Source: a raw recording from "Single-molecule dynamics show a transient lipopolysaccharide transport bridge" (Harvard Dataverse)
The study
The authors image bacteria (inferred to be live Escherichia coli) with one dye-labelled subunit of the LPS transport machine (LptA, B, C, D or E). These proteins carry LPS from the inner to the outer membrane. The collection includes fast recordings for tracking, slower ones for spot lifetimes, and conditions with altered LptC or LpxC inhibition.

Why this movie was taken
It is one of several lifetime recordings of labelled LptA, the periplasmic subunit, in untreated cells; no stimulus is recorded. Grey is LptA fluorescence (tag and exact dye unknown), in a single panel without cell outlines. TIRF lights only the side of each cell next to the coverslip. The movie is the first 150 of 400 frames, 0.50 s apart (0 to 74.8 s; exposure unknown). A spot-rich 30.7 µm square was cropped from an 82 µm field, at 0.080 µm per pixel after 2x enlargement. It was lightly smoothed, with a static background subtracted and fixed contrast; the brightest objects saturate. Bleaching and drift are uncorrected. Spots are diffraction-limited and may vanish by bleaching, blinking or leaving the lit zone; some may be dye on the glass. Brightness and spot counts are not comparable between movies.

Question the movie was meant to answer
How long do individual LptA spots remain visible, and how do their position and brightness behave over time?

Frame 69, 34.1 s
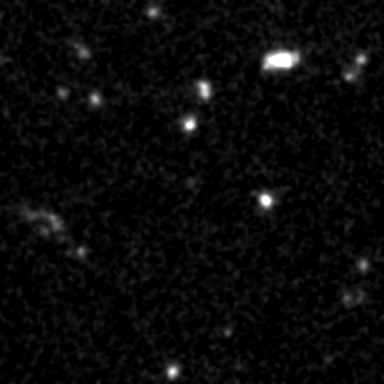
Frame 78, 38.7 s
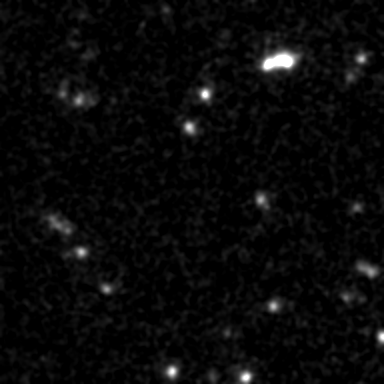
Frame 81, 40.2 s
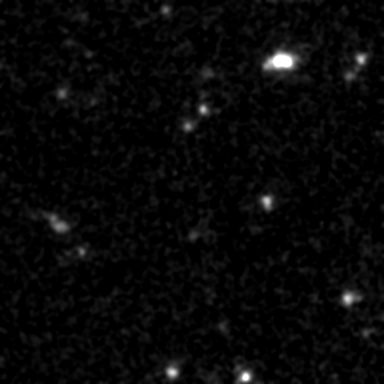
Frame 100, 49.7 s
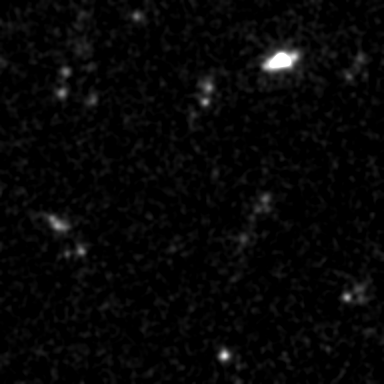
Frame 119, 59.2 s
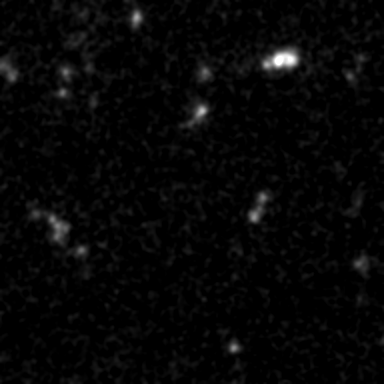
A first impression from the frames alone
Several neighbouring LptA sites empty within about 2 s, and at least two refill in place near 62-66 s. Seen: sites held for tens of seconds in the row, the pair and the top spot dim or vanish together around 34-36 s, while bottom spots stay bright. Two row positions are lit again at 62-66 s, within about 0.1-0.25 µm of where they were. Independent docking, release or bleaching should not be grouped in space and time. Inference: either these cells lifted slightly out of the evanescent field and settled back, or a shared change released LptA from bridges that remained. The first would turn apparent site memory into cell movement, so it affects how every lifetime here is read.

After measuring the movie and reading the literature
Neighbouring LptA spots vanish close together, perhaps coincidentally
In one recording, five neighbouring spots of a bacterial transport protein went dark one by one over about 5 seconds in three separate footprints, a grouping slightly tighter than shuffled data give but not seen in five other recordings, so coincidence remains the likeliest reading and cells lifting off the glass fits poorly.

The tests that would settle the cause (a membrane marker, cell outlines, a dye control, the remaining 250 frames) cannot be run here, and one test went against my first verdict. A space-time scan picks out this event as the tightest cluster in the movie: 6 of 32 ends of long tracks within 8 um and 5 s, p = 0.013 for four settings. One of the six merely blinked; without it, 5 of 31, p = 0.07. The event was chosen by eye from six movies, and 0 of 5 others show one. Grouping is therefore suggestive, not established.

LptA links the two membranes, so a fixed spot is presumably a docked molecule. The losses are real, but looser than described: R3 at frames 63-65, R1 gradually, then P1, R2 and T1 within about 1 s near frame 71. They lie in three elongated footprints, probably three cells. Simultaneity is about 5.5 s, not 2 s; still-frame excerpting tightened it.

Lift-off fits poorly. In the row, the middle site R2 held its brightness while one end was gone and the other was halved. In the pair, Pl lit at frame 65 and stayed lit. Stable spots elsewhere did not move or widen. A small local movement cannot be fully excluded.

Did molecules hop? When P1 vanished, an equally bright spot lit 1.3 um away within 1 s. That is 1 of 5 losses; T1 has only a partial match. Brightness-matched relocation is not in excess in any of six movies (main 2 of 48, 2.4 expected), and in that footprint a new spot follows 22% of frames within 1.5 s anyway. Hopping is unproven.

Pairwise tests (p >= 0.83) and field-wide timing (p = 0.83) show no excess, but have little power for one cluster (20%; scan 31% for a group of five). Another LptA movie shows strong synchronous track loss that is purely drift, a caution for static-site lifetimes.

The refills were separate: R1 at 61 s, 0.13 um away; R3 at 64.6 s, 0.31 um away; the row had brightened from about 49 s. Reuse of long-empty sites exceeds expectation in only 2 of 4 LptA movies.

The source paper could not be opened. The nearest paper opened, PMC8727689, covers LPS-dependent complex stability, not single-spot losses. Verdict: ordinary turnover with a coincidence, about 65% likely; a shared trigger is possible but rests on one event.

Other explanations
1. Shared biochemical release across neighbouring sites, about 8%. For: scan cluster, P1, R2 and T1 within 1 s. Against: three separate footprints, R3 lost 3-4 s earlier, R1 gradual, simultaneous gains at Pl and Pm, 0 of 5 other movies. Mechanism untested.
2. Cells lift out of the evanescent field and settle, about 7%. For: row empties by about 85% and later refills near R1; a small local movement could group losses. Against: R2, in the middle, held steady while R3 at one end was gone and R1 at the other halved; Pl stayed lit; refills are 3.5 s apart. Not tested with a marker.
3. Bleaching or blinking alone, about 15%. For: mean signal falls about 4-fold, partly background; T2 goes dark and returns. Against as sole cause: new spots appear late in the movie.
4. Focus, drift or illumination glitch, about 3%. Against: drift <=0.6 px, unchanged widths, stable distant spots. For: R, P, T and M2 all look blurred or split in frame 71, though distant spots do not widen.

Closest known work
Nearest paper opened: PMC8727689 (passages). Lpt complex stability depends on LPS, and LptA is degraded when LPS synthesis is blocked. Same: bridge disassembly. Differs: protein levels in perturbed cells, no single molecules, no seconds-scale events. Left as new would be only a possible grouping of losses in one movie, not established.
PMC10842706 (source): not openable; by title, transient bridges in the same data.
PMC7237710 (thanatin, LptC-LptA interaction): abstract only; drug-induced.
PMC13742822: opened (1,786 characters, no match); structure of docking.
PMC12738788: opened (passages); structures only.
PMC11052386: opened (passage); interaction modelling.

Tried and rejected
My first claim that the grouping is no tighter than chance: withdrawn after the scan.
My first claim that two losses were matched by equal gains: narrowed to 1 of 5 clean, 1 partial; brightness-matched relocation shows no excess. Unmatched relocation: main 35 of 74, 30.3 expected, p = 0.13; nominal hits in other2 (p = 0.045, 0.0125) and LptB (p = 0.001, 0.029), uncorrected.
Drift or focus jump: rejected in main, found in other3.
First reoccupation test counted short blinks; replaced by a check.
Could it come from processing? The static background, contrast and mild smoothing cannot make a local step loss. The spot-rich crop gives the eye many candidate groups, still-frame excerpts made 5.5 s look like 2 s, and 8-bit clipping hides dim residual signal.
Cannot be run here: frames 151-400, membrane marker, outlines, dye control.

